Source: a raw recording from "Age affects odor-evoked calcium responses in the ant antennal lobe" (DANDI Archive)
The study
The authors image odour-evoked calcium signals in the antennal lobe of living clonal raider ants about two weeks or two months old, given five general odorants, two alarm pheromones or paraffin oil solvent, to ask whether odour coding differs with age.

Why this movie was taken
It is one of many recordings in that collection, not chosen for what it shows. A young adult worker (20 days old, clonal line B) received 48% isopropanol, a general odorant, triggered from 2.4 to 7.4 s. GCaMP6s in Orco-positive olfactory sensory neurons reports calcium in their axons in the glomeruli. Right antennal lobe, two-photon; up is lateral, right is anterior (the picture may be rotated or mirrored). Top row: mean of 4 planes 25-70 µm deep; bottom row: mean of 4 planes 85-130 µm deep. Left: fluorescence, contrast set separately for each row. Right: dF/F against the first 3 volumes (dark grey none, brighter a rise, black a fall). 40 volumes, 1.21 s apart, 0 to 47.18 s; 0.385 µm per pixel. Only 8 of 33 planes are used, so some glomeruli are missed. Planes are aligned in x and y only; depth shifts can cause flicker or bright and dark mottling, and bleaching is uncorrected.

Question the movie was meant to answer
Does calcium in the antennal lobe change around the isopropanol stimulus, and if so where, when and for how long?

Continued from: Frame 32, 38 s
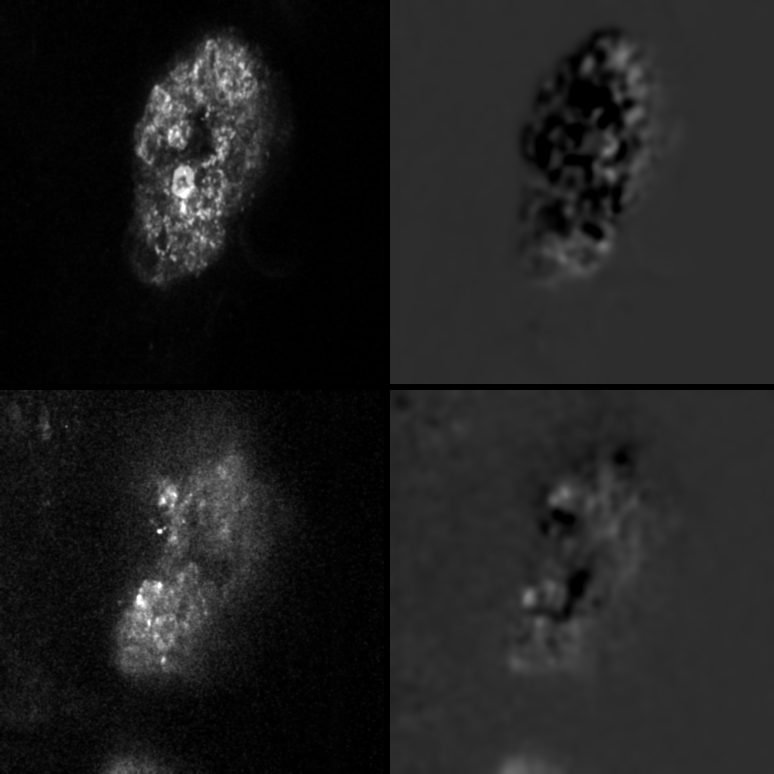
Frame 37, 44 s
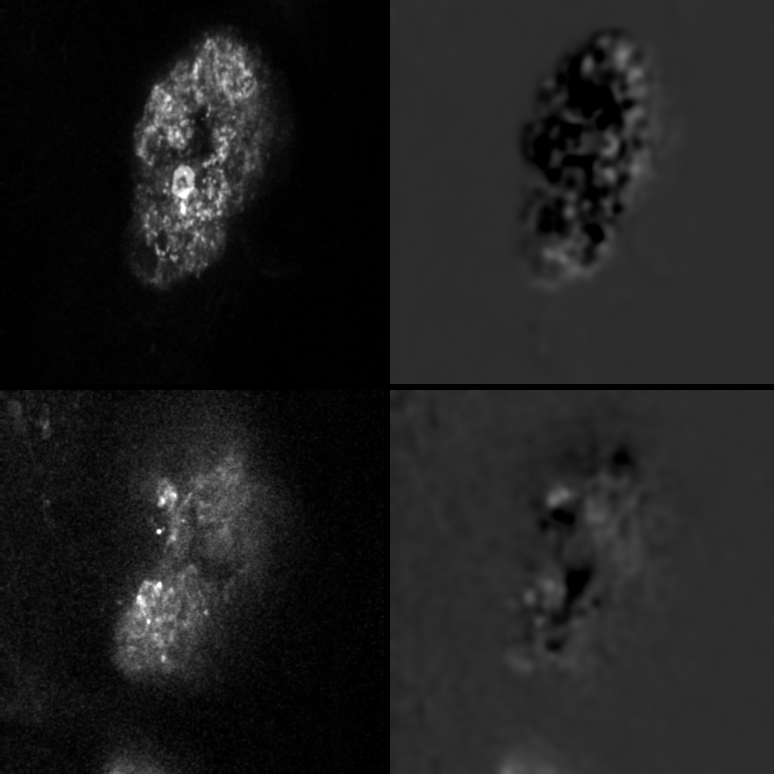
The sensory terminals of the deep lobe are close to their starting signal about 36 s after the isopropanol trigger ended, and no new calcium response appears. The medial rise continues to thin, leaving faint patches, and averages out near zero by about 41 s. The small posterior-lateral group that rose at 33 s loses more than half of its signal; this fits either calcium clearance after brief spontaneous firing or a passing focus shift. The faint deep lateral and anterior rise fades only slightly.

Some medial terminals now fall below baseline, including part of the glomerulus that answered isopropanol most strongly: a small dark spot forms on its medial rim by about 41 s and is strongest at 44 s, while the longer dark strip holds its place. Bleaching or a slight depth change probably explains this better than inhibition arising so long after the odour, though reduced resting firing after strong activation is possible. The shallow medial dark patch also deepens again, so its easing at 38 s was not lasting recovery. With borders and ringed glomerulus steady, the shallow falls reflect lingering misalignment. In the deep medial group, the odour response has ended by about 40 s, within the uncertainty set by bleaching and focus.

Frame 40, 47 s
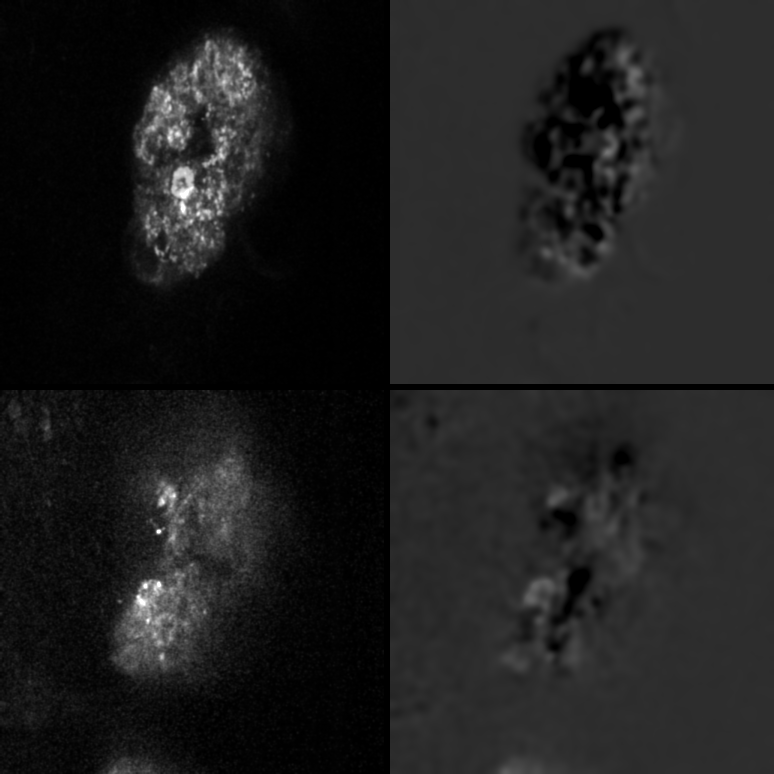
Most of the deep lobe's sensory terminals stay near their starting signal as the recording ends, about 40 s after the isopropanol trigger ended, but one small patch rises again. At the posterior-lateral edge of the deep medial group, separate spots at 45 s join into an arc by 46 s that persists at 47 s, at roughly a fifth to a quarter above baseline. Receptor axons lining part of a glomerular rim could be firing spontaneously. However, bright terminals there also rearrange and the shallow medial tip dims, so a slight depth shift is at least as likely.

The deep lateral and anterior rise is barely detectable, and the dark patches hold their places, as expected from incomplete realignment. The clearest evidence of isopropanol input therefore remains the selective early rise, brief in shallow lateral terminals and longer in the deep medial glomerulus, which returned to baseline by about 40 s with only a few seconds of its decline hidden by the ant's movement.

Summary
Orco-positive sensory neurons carry odour information from the antenna to glomeruli in the antennal lobe. GCaMP6s in their axons reports calcium entry at this input stage, not the lobe's output. Before the trigger, the terminals were near baseline. By 4.8 s, calcium had risen in lateral terminals at both depths, at the shallow medial end and, faintly, along the anterior edge. By 6 s a deep medial glomerulus rose steeply, and by 10 s its signal had about doubled while shallow lateral input was fading. A labelled structure medial to the lobe, possibly the opposite antennal lobe, also brightened from 7 s. At 15 s the shallow lateral rise was almost gone, but the deep glomerulus remained strong; it had fallen to about +55% by 21 s. At 22 s the brain moved abruptly, probably through muscle contraction or body movement, and different terminals entered both slabs. By 25 s the deep slab had largely realigned, and the glomerulus resumed its decline from about a third above baseline, reaching baseline by about 40 s. Lasting falls in the shallow lobe fitted incomplete realignment there.

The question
Largely yes. Calcium rises around the isopropanol stimulus, and the onset and selectivity are clear. The frames from 4.8 to 7 s show the lateral and shallow medial rises, then the deep medial one, while the brightest shallow glomerulus at rest barely changed. The shallow lateral response lasts roughly 10 s, nearly gone by 15 s. The deep medial response plateaus from about 8 to 13 s and decays over some 25 s, until about 40 s; the movement masks it only around 22 to 23 s, and bleaching and focus make its end approximate. A second isopropanol trial in this ant shows the same order and a similarly slow deep decay, with a larger deep rise and no abrupt movement, whereas its propionic acid trial shows no clear odour-locked rise. That argues against a purely mechanical effect. Falls below baseline are unresolved; with no solvent trial examined and only 8 planes, odour specificity is not fully established and the set of responding glomeruli is incomplete.

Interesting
1. Input to the deep medial glomerulus outlasts shallow lateral input, although both use GCaMP6s, and this repeats in the second trial. Its receptor neurons may keep firing, its terminals may load more calcium, or internal stores may prolong the signal, as in fly receptor terminals after a 5 s odour [PMC3226658]. I am confident of the difference, less so of its cause. Lower concentrations, antennal recordings and blocking store release could separate these.

2. The shallow middle falls below baseline from 7 to 10 s, before the large movement. Local interneurons could be suppressing sensory terminals, as GABA does in flies. Confidence is low, because slow drift fits too, and similar shallow falls develop in the propionic acid trial without a clear odour response. A calcium-insensitive second marker, solvent trials and GABA-receptor blockers would test it.

3. A patch at the posterior-lateral edge of the deep medial group responds with the odour, sinks, then brightens at 33 to 36 s and again at 45 to 47 s, ending as an arc of bright terminals. This could be renewed or spontaneous firing of receptor neurons sharing a glomerulus. Confidence is low, as focus shifts could do this and the second trial shows no such jump. Long odour-free recordings with depth correction, before and after silencing the antenna, would help.

